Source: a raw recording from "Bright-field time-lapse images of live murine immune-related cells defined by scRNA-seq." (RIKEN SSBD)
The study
The depositors filmed single live mouse cells in bright field, then isolated each with an automated cell picker and profiled it by single-cell RNA sequencing, which gave the cell its type. One set covers three cell lines (T cell, leukemia, hematopoietic progenitor), the other primary blood mononuclear cells (CD4+ T, CD8+ T and B cells).

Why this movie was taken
It is one of many recordings pairing a cell's label-free appearance with its sequenced type, and was not chosen for a particular event. It shows one cell typed as hematopoietic progenitor line; the three lines were apparently imaged as a mixture (inferred from the file name). Nikon Ti2-E, 20x objective, one focal plane. Grey levels are optical contrast and depend on focus; there is no reporter. 30 frames, 1 min apart, 0 to 29 min. The field is a 32 x 32 µm crop, enlarged 4x to 0.08 µm per pixel, with fixed contrast and no averaging. The crop appears re-centred on the cell in each frame, so travel across the dish cannot be read. No treatment or control is recorded; medium, temperature and substrate are unknown.

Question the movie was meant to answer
What do this cell's outline, size and internal texture look like in bright field, and do they change over 29 min?

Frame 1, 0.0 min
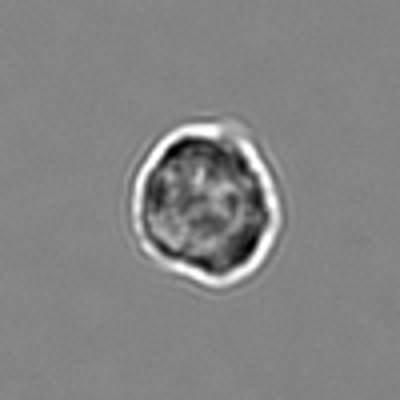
This is a single mouse hematopoietic progenitor-line cell, a non-adherent blood precursor kept in culture. Cells of this kind typically have a large nucleus with prominent nucleoli, a modest rim of cytoplasm carrying mitochondria and vesicles, and a thin actomyosin cortex under the membrane. The cortex pulls the cell toward a sphere; where it weakens or actin polymerises locally, the membrane bulges or ruffles. The recording asks how much of that shape and internal organisation shows without labels, and whether it holds over 29 min, before the cell's identity is read from its RNA.

At the start the cell is compact and intact, about 12 by 13 µm including its bright refractile edge, which fits a rounded cell with little spreading. The cortex is not under perfectly even tension: the outline is faintly angular, with one blunt corner and a flattened flank. At one point the sharp edge gives way to a small, pale patch that protrudes slightly, probably a thin ruffle or small bleb, though a membrane fold out of focus would look similar. The interior is coarsely mottled, as expected of organelles around a nucleus. A curved boundary near the middle may be nuclear envelope and the darker patches inside it nucleoli, but one focal plane cannot settle this. The cell shows no cleavage furrow and no sign of collapse.

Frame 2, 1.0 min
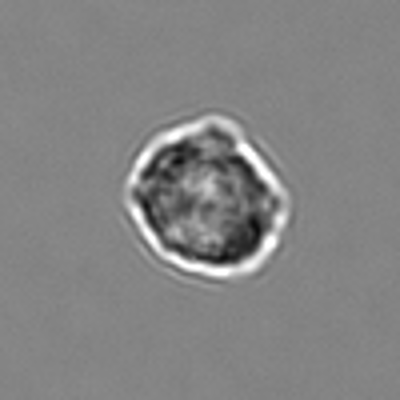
The progenitor's cortex is actively remodelling: within one minute the cell has pushed out a small lobe and changed its overall shape. The lobe sits where the pale patch was, and it now looks like a shallow cap with mottled contents, a fainter edge and a notch where it meets the straight neighbouring flank. That favours a cytoplasm-filled protrusion over a membrane fold out of focus. Either a bleb, driven by pressure where the cortex is weak, or a blunt actin-driven protrusion could form this fast, and bright field cannot separate them.

Smaller bulges with a weakened edge have appeared on two opposite flanks, while the formerly flattened flank has rounded out. The cell is now about 13 by 13 µm, wider but hardly shorter, so it has probably redistributed its contents rather than swollen. The internal mottling has also rearranged, and the curved boundary is no longer clear, which weakens its reading as nuclear envelope; rotation or a focus shift could contribute.

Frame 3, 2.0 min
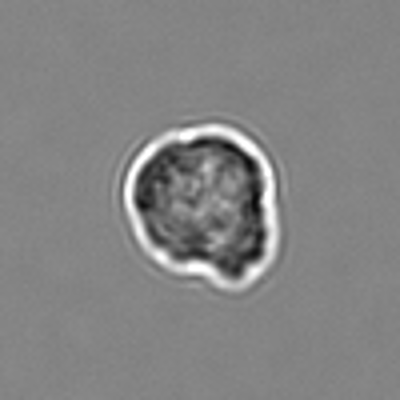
The progenitor keeps redistributing its protrusive activity. The cap-like lobe has gone, leaving a smoothly rounded flank, and a broader lobe now bulges from nearly the opposite side. A sharp notch on one side and a shallow dent on the other set it off from the cell body. Its mottled, dark contents suggest that cytoplasm fills it, possibly with organelles. The two smaller bulges with weak edges have also been lost as separate features, and a strong edge now surrounds the cell.

One reading is that actomyosin recovered under the old lobe and pulled it in, while the cortex yielded or actin pushed elsewhere. In other cells, blebs typically retract within a minute or two, so the timing fits. However, this loose cell could instead have rolled, carrying the same lobe around; the changed internal pattern cannot distinguish these. At about 12.5 by 13 µm, the cell shows no clear change in overall size, so reshaping explains this better than swelling.

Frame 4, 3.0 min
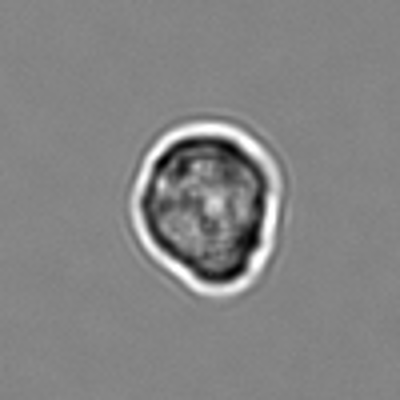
The progenitor is absorbing its lobe into a blunt, tapered end rather than snapping it back. The sharp notch on one side has opened into a nearly straight flank, and a shallow dent now marks the other side. The lobe is smoother and sits a little further round the edge, with finely mottled contents continuous with the cell body. A bleb would probably have shrunk as actomyosin re-formed beneath it. This persistence with a broad base therefore leans toward cytoplasm flowing into a wider protrusion, although a small roll of the cell could give the same shift.

The cell is now about 12 by 14 µm, slightly longer and narrower, which fits mild elongation without clear swelling. Elsewhere its outline is smoother, suggesting more even cortical tension. The dark band inside the edge is thicker and more continuous, but a focus change could cause that, so it does not show cortical thickening. The internal mottling has rearranged again, and no nuclear boundary can be identified with confidence.

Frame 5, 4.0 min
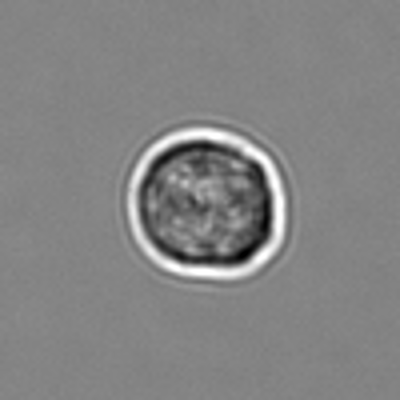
The progenitor has pulled in its tapered end and rounded up, so cortical tension has probably regained control of its shape. In one minute the cell has gone from about 12 by 14 µm to about 12.5 by 12.5 µm, and a slightly flattened base now lies where the lobe was. Actomyosin contracting under the lobe would return its cytoplasm to the body this way, though the cell could also have rolled and turned the lobe toward or away from the viewer.

Because the lobe was visible in only two frames, the earlier lean away from a bleb now looks too strong: a slowly retracting bleb fits as well.

Rounding is incomplete. A blunt corner remains beside the flattened base, and a small step in the edge sets off a low bulge on a neighbouring flank, perhaps the next weak point in the cortex. The internal mottling is finer and more even, with the bright central spot gone, but rolling or focus could explain that.

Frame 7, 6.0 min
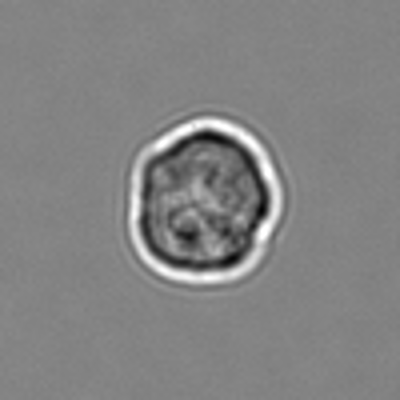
The progenitor's return to a rounded shape was brief. Its outline stayed nearly circular, about 12.5 µm across, at 5 min, then buckled within the next minute to about 12 by 13.5 µm. A narrow notch now indents one flank, where a shallow dent had already formed at 5 min, and a broad, slightly concave flank lies roughly opposite, between two blunt corners. Inward bending at separate places suggests uneven cortical pull, with displaced cytoplasm filling out the ends. However, bulging on either side of a fixed patch of cortex would also leave a notch.

The low bulge flagged at 4 min was still faintly present at 5 min but has not grown into a lobe, so that guess about the next weak point is not supported.

A compact dark body now lies within a curved boundary off-centre. It could be a nucleolus or a vesicle cluster; rolling or a focus shift may simply have brought it into view.

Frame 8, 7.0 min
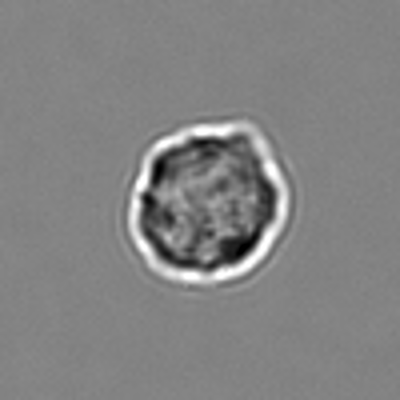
The progenitor has swapped a few large dents for many small ones, so its cortex now seems to be yielding and pulling at several sites at once. The narrow notch has opened into an almost straight flank and the concave flank opposite has filled out. Meanwhile, a pointed corner has pushed out elsewhere, and a small step has formed on another flank. The corner has a faint edge and pale contents, like the patch at 0 min that preceded the first lobe. It is probably a small bleb or a thin actin-driven ruffle, though rolling could have turned an existing bump into profile.

At about 13 by 13 µm, the cell is slightly wider and shorter, which fits reshaping without clear swelling.

A dense dark block now lies under the edge near the former notch, perhaps folded membrane or crowded organelles, although focus could deepen it. The compact dark body and its curved boundary can no longer be recognised, so neither a nucleolus nor a vesicle cluster is supported.

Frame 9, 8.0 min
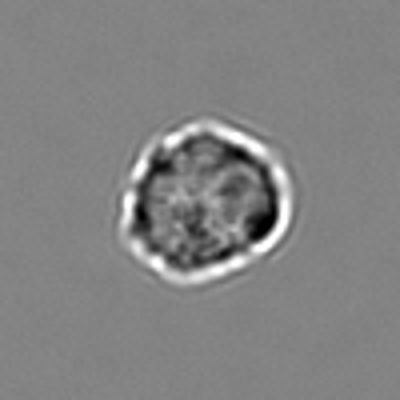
The progenitor has kept reshaping its surface and probably did not turn as a whole. The pointed corner, the small step on the opposite side and the dense dark block under the edge have all shifted around the outline in the same direction, by roughly 30 to 40°, which at first suggests rotation. However, the internal mottling shows no matching turn, and another dark patch under the edge, between the corner and the step, has stayed almost where it was. Either these three sites changed independently, or part of the cortex slid over an interior that did not follow; features could also be mismatched across a one-minute gap.

The former step is now a faint-edged, blunt corner, and a small break in the strong edge has appeared on the flank between it and the pointed corner, probably small blebs or ruffles. At about 14 by 13 µm, the profile is only a few per cent larger, which is no clear swelling.

The dark block's reappearance under a displaced stretch of edge makes a momentary focus effect less likely, but does not identify it. A curved boundary again surrounds a grey patch; nucleus or vacuole remains a guess.

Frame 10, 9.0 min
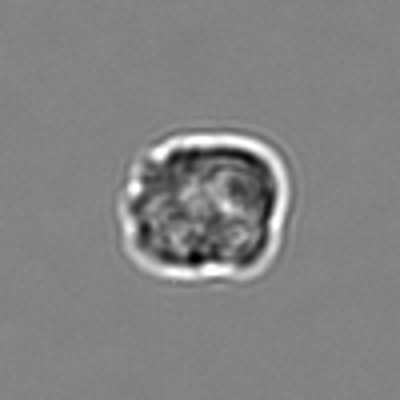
The progenitor has reshaped in place. The break in its strong edge and the curved boundary around a grey patch both stay roughly where they were, while the outline between them changes. The pointed corner has flattened into a smooth arc, and two shallow dents now set off a low, rounded lobe where the dense dark block lay. Cortical contraction at the dents could squeeze cytoplasm into this lobe, though a weak cortex bulging between firmer patches would look the same. The break has widened into a pale, faint-edged stretch between two bright points, which fits a small bleb or thin ruffle.

The cell has shortened to about 14 by 12 µm but has become squarer, so its projected area stays near 135 µm². The corner's cytoplasm has therefore probably been redistributed within the profile, with no sign of volume loss or of marked thickening along the viewing axis.

The dark block has largely gone, so it was probably a transient fold or crowding rather than a stable organelle. The grey patch is now smaller and darker; its persistence favours a real internal structure, perhaps a nucleolus.

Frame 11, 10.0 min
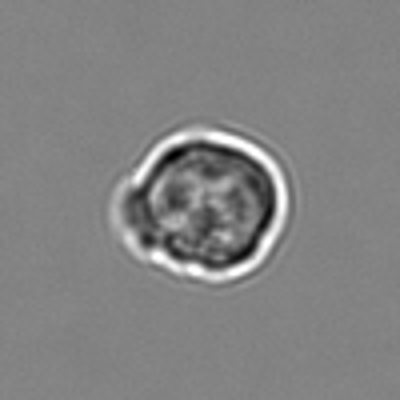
The progenitor has probably formed a bleb: a broad cap, about 6 µm across its base, now protrudes beside the site of the pale break, while the rest of the cell rounds up. The cap has a faint edge and fairly even grey contents, and a dark arc continues the body's outline beneath it. This fits membrane lifting off the old cortex as pressure drives in cytoplasm. An actin-driven protrusion pressed against a large nucleus could leave a similar arc, since the mottled, rounded interior beside it may be nucleus.

The low lobe between the two dents has merged into the rounder body, perhaps supplying cytoplasm to the cap. The internal mottling fits that of a minute ago best after a turn of about 16° in the image plane, so the cell probably rotated a little while the cap formed. The break and the dent on the neighbouring flank have moved toward each other, so turning alone cannot explain the new shape. At about 14 by 12.5 µm, the projected area is almost unchanged, which fits redistribution of cytoplasm into the cap rather than swelling.

Several dark patches now fill the interior and the earlier grey patch cannot be traced with confidence, weakening its reading as a nucleolus.

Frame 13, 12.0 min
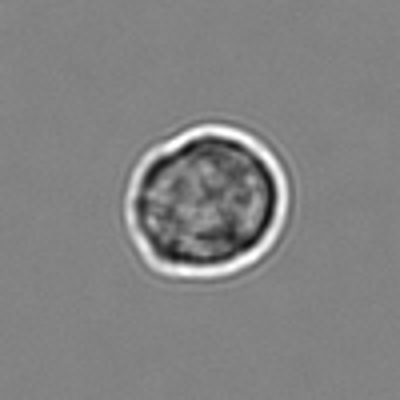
The progenitor has taken back its cap and rounded up, then begun to reshape again on the same side. The cap is gone by 11 min, so it was visible for less than two minutes. That brief life strengthens the bleb reading: actomyosin probably re-formed under the membrane and drove its cytoplasm back. Rolling could also have turned the cap out of profile, and an actin-driven protrusion could collapse this fast. A continuous strong edge now encloses the cell, so the weak stretch has closed or turned out of view.

Rounding is again short-lived, as at 5 min. By 12 min a shallow dent and a blunt corner bracket a broad, low bulge, which suggests renewed uneven cortical pull. Its edge stays sharp, so it does not look like another bleb. The profile is about 13 by 12.5 µm, close to earlier rounded states, which argues against lasting swelling or shrinkage.

The arc beneath the cap has disappeared with it, and no nuclear boundary is clear. The mottling turned finer, then patchier, and a dark bar now lies near one flank; rolling or focus could explain these changes.

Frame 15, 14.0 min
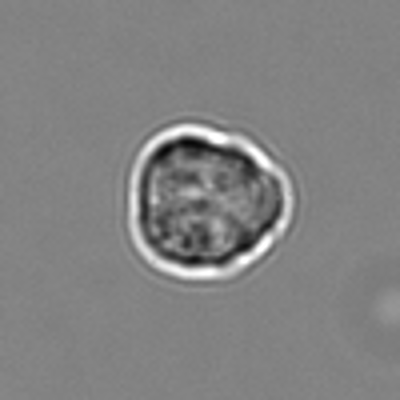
The progenitor has probably formed another bleb, after a minute of broader buckling. At 13 min its cortex was faceted, with one flank slightly concave beside a blunt, tapered end, and the profile was about 13 by 13 µm. Between 12 and 13 min the internal mottling matches best after a turn of about 16°, in the same sense as between 9 and 10 min, so the cell probably rotated slightly as it buckled. By 14 min the tapered end had rounded off and a cap about 5 µm across its base protruded elsewhere, between two notches. Its thinner edge, even grey contents and faint arcs at its base resemble the 10 min cap, fitting membrane lifted from old cortex and filled with cytoplasm. An actin-driven lobe that excludes organelles would look similar, and the arcs could be optical fringes.

That flank had a strong, smooth edge at 12 and 13 min, so a visible pale break is not a necessary forerunner, unless rolling brought the cap into profile. The opposite flank has straightened, and the cell is now about 13 by 12.5 µm, as at 12 min, which supports redistribution without clear swelling.

The dark bar became a branched patch, then separate spots near the same flank, perhaps shifting organelles.

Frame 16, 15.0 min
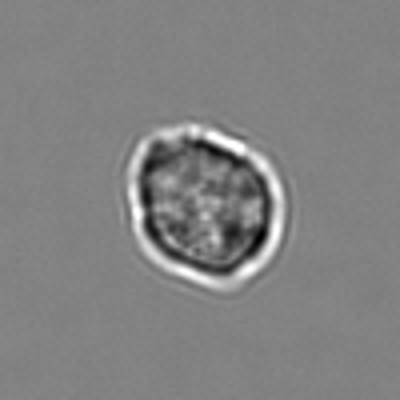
The progenitor has withdrawn its second cap and loosened its edge at another site, so protrusion again moves around the cell rather than building one lasting front. The capped flank is now smoothly rounded with a strong edge, and its two notches are gone. The cap was absent at 13 min and again now, a lifetime of under two minutes that matches the 10 min cap. This supports a bleb retracted by re-formed actomyosin, though rolling could have hidden it.

On a flank that was smooth a minute ago, the edge is now pale and uneven over about 3 to 4 µm. An oblique dark band beneath it seems to continue the body's outline, so this is probably a small bleb or thin ruffle; a tilted membrane fold is also possible.

A blunt corner elsewhere and a slight kink in another flank suggest uneven cortical pull. At about 12.5 by 13.5 µm, the cell has changed its long axis without clear swelling. The mottling has rearranged, with no identifiable nucleus.

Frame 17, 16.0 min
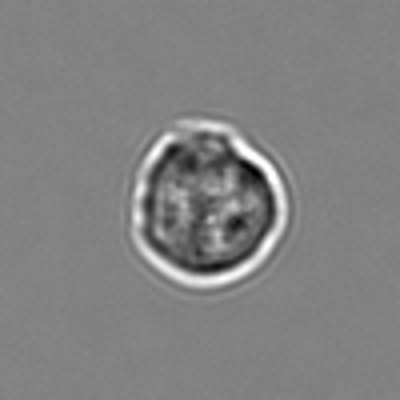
The progenitor has probably inflated the weak stretch of its edge into a third cap, about 5 µm across its base, while cortical tension rounds the rest of the body. The cap overlaps the pale region seen at 15 min but reaches a little further round. On one side its edge overhangs the end of the body's strong edge across a pale gap, and on the other it joins at a shallow notch. This fits membrane lifting off the cortex and supports the earlier bleb reading over a simple tilted fold, though an actin-driven ruffle could also overhang.

The cap's contents are mottled, unlike the even grey of the two earlier caps, so organelles may have entered, or the cap may overlie the cell body. A dark spot on the far side of the cell stays nearly in place, which argues against a large roll.

The blunt corner has smoothed away. At about 12.5 by 13.5 µm, the cell is redistributing its contents without clear swelling.

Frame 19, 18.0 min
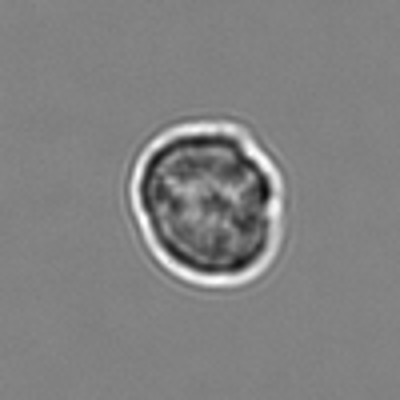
The progenitor widened its third cap before taking it back, then loosened its edge on a neighbouring flank. At 17 min the cap's base had spread from about 5 to 7 µm and its profile had become tapered, with mottled contents beyond a dark band that partly continued the body's outline. By 18 min a smooth, strong edge replaced it. Membrane peeling further from the cortex before actomyosin re-formed could explain this. The cap appeared in two frames, so it outlasted the first two; that slower course and its blunt taper leave more room for an actin-driven protrusion.

The notch bordering the cap stayed nearly in place as the cap vanished, which argues against rolling in the image plane, though tilting remains possible. Further round, the edge is now thin and pale for about 4 µm beside a bright point, like the weak stretches at 9 and 15 min that preceded caps.

At about 12 by 13.5 µm, the cell shows no clear swelling. The persistent dark spot has blurred or shifted, so its identity remains open.

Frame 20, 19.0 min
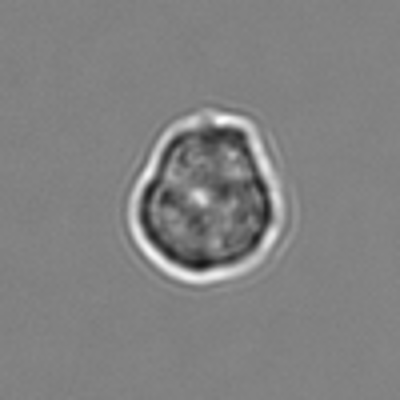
The progenitor has drawn in its flanks and pushed one end into a broad lobe, so its whole body is now pear-shaped rather than capped by a local bleb. Shallow dents on opposite sides set off the lobe, which is about 7 µm wide. Its mottled contents run into the body with no arc between them, unlike the 10 and 14 min caps. Actomyosin tightening around the waist could squeeze cytoplasm, and perhaps organelles, into this end; expansion of the end alone would leave a similar waist. The dents are too shallow to suggest a cleavage furrow.

The lobe's tip carries a small, faint-edged break, probably a tiny bleb or ruffle. The weak stretch from 18 min has not become a cap; its flank is now flatter and more strongly edged, so such stretches do not reliably predict caps, unless the cell rolled.

At about 12.5 by 14 µm, the cell is slightly longer, which fits elongation without clear swelling. A bright central spot has appeared, but focus or rolling could explain it.

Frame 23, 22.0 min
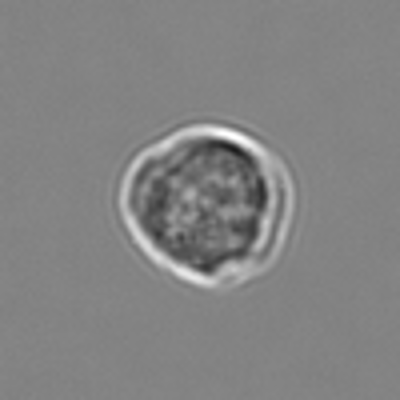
The progenitor has drawn in its 19 min lobe and gone on buckling, as cortical tension pulls the body round and then loses control of one side. By 20 min it was a rounder cell with one nearly straight flank. At 21 min it had a pointed base, and the edge had thinned on the side opposite the straight flank, as in earlier weak stretches. By 22 min that weak side bulges low beside a shallow dent, and a small pale break interrupts the edge near the base. Cytoplasm pushing into a weakened cortex, or a broad actin-driven bulge, could each do this, and turning could contribute.

The pale crescent along the formerly straight flank is almost certainly not lifted membrane. Its outer line lies a constant 1.3 µm or so outside the inner one and has strengthened steadily since 20 min, while the empty medium has grown smoother, as it does when two exposures are averaged. The image is therefore probably a blend of two views of the cell, slightly displaced, so the crescent reports no bleb.

Allowing for that displacement, the cell is about 12.5 by 13 µm, with no sign of swelling. The finer, fainter mottling cannot be read as organelle movement, because two interiors overlap.

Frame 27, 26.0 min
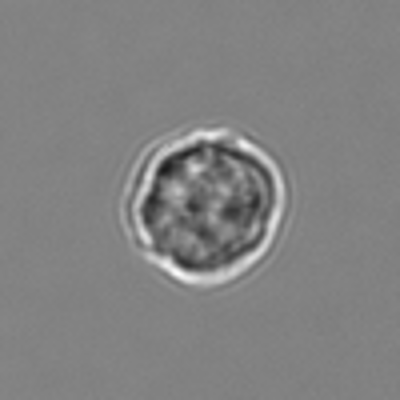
The progenitor keeps changing its outline without the lasting, cell-wide separation of membrane that the doubled edges suggest. Its base was tapered at 23 min, and a small pale patch interrupted the edge beside the base at 24 min. At 25 min one side was drawn into a pale, pointed bulge beside a straightened flank, probably a short-lived bleb or ruffle. By 26 min that point has gone and the outline is crinkled at many sites, with a small overlapping break elsewhere. This fits a cortex that yields and recovers locally, as earlier in the movie.

The pale crescents on opposite flanks at 23 and 24 min are best explained by two blended views of the cell about 1.3 µm apart. Both flanks along one axis are doubled by the same distance, while the edges across it stay single. One view's edge strengthens as the other's fades, so that by 26 min only a thin outer rim remains of the view that dominated at 22 min. The empty medium is smoothest at 24 to 25 min, by the amount expected for an equal average. Neither a narrow inner body nor cortex re-forming under displaced membrane is therefore shown.

Allowing for the displacement, the cell is about 12 by 12.5 µm at 26 min, with no sign of swelling. The coarser mottling is partly the sum of two interiors.

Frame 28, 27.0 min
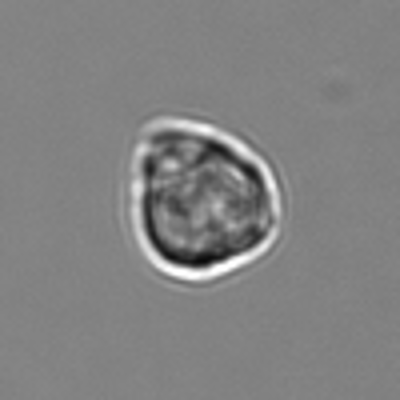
The progenitor has exchanged many small crinkles for one blunt, tapered end, probably by pulling its cortex tighter along the flanks while cytoplasm moves into a weaker region. The flanks on either side of this end are now nearly straight, and the overlapping break of 26 min is gone. Turning could have brought the end into profile, but the loss of so many separate crinkles within a minute points to a real rise in tension along the flanks.

The end's edge is pale and partly interrupted, which suggests fresh bleb membrane or an actin-driven ruffle. Its contents are mottled, including a bright spot, so it resembles the 19 min lobe more than the clear-filled caps. A dark wedge partly separates it from a rounded interior, perhaps the nucleus, although old cortex or a fold could look similar.

At about 12 by 13 µm, the cell shows no clear swelling.

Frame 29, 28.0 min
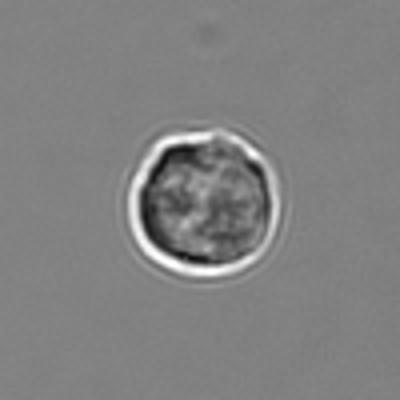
The progenitor has drawn in its tapered end and rounded up, so cortical tension has probably pushed that cytoplasm back into the body. The straight flanks are now curved and only a blunt corner remains near the former end, which therefore lasted less than two minutes. The bright spot and dark wedge inside it are gone too, so the wedge was more likely a fold or transient cortical boundary than a stable nuclear border. A dark internal patch stays nearly in place, which argues weakly against a large roll.

Rounding is again incomplete. A slight kink marks one flank, and next to the blunt corner the strong edge breaks into a small, pale peak. There, a shallow bulge about 4 µm wide lacks the dark inner band, which fits a young bleb or thin ruffle over weakened cortex.

At about 12 by 12 µm, the profile is slightly smaller, probably because the cell has thickened along the viewing axis, though volume loss cannot be excluded.

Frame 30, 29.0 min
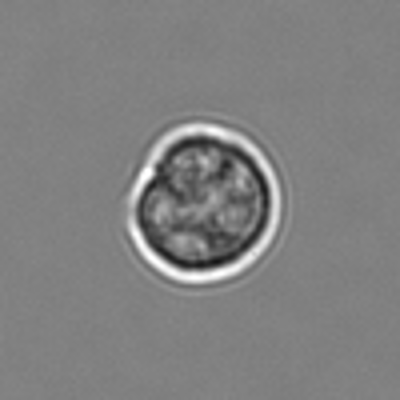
The progenitor has probably filled out and re-tensed the weak stretch of 28 min: the pale peak, shallow bulge and adjoining blunt corner have merged into one broad, smooth lobe with a strong edge. Cytoplasm moving in while cortex re-forms beneath the membrane would do this, although the lobe could also have turned into view. A notch at the former kink now sets off one side of the lobe, and a dark streak runs inward from it, perhaps folded or contracting cortex. The lobe has no matching notch opposite, so this is not a cleavage furrow.

The more even dark inner band and coarser mottling could reflect focus or rolling; no nucleus can be identified. At about 12 by 13 µm, the profile has regained its starting size, which weakens the case for volume loss at 28 min.

Over 29 min the cell has stayed near 12 to 14 µm and intact, while its outline and visible texture kept changing. Its steady features are therefore size and restless cortical activity rather than a fixed shape.

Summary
A rounded, loosely attached cell holds its shape by balancing actomyosin tension in its cortex against internal pressure. Where the cortex weakens or detaches, cytoplasm can push the membrane out as a bleb within tens of seconds (PMC9337749); cortex then re-forms beneath it and retracts it over 1 to 2 min (PMC4632591). That mechanism is known from other cells and is inferred here. This progenitor behaved consistently with it. It pushed out a lobe at 1 min and another on nearly the opposite side at 2 to 3 min, then rounded up by 4 to 5 min and buckled at 6 min. Probable blebs appeared as caps at 10, 14 and 16 to 17 min, the first two lasting under two minutes. At 19 min the whole body became pear-shaped, and at 20 to 22 min it rounded and bulged again. A pointed bulge at 25 min and a tapered end at 27 min each lasted under two minutes, and a smooth lobe remained at 29 min. The doubled edges at 20 to 26 min are almost certainly two blended exposures, not lifted membrane. The cell neither divided nor collapsed.

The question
The movie answers this partly. The outline is clear: a sharp edge encloses a rounded but irregular cell that changes almost every minute, from faintly angular (0 min) to notched (6 min), nearly round (11 min), pear-shaped (19 min) and lobed (29 min). Projected size stays near 12 to 14 µm, with no lasting trend; the start and end are both about 12 by 13 µm, or 122 µm² including the bright edge. One focal plane gives no volume, so small changes could be missed. Internal texture is coarsely mottled and mostly loses its pattern within a minute. Only at 9 to 10 and 12 to 13 min does it clearly carry over, turned by about 16°, so the cell rotates at times. Otherwise organelle movement, rolling and focus cannot be separated, and no nucleus is identifiable. Size and texture at 20 to 26 min are less reliable because two views overlap. One cell cannot show which features distinguish progenitors from the other lines.

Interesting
1. Protrusions recur at changing sites without a lasting front. This could mean an unpolarised, contractile cortex, or stress from handling or imaging. I am confident of the recurrence, less so of the sites, because the cell can turn. Imaging F-actin, myosin and membrane in 3D, with myosin inhibition and reduced light, would test this.

2. Every distinct protrusion was brief: the caps at 10 and 14 min were seen in one frame each, the cap at 16 to 17 min in two, and the tapered end at 27 min in one. This could mean that cortex re-forms quickly under each one and pulls it in. Confidence is moderate for the short lifetimes, low for the cause, since tilting could hide a protrusion. Membrane and actin imaging every few seconds would show where cortex re-forms.

3. Some protrusions look clear and others mottled (10 and 14 versus 16 and 19 min). Organelles may enter only those with a wide or lasting opening to the body. Confidence is low. Mitochondrial and nuclear dyes with confocal stacks would test it.

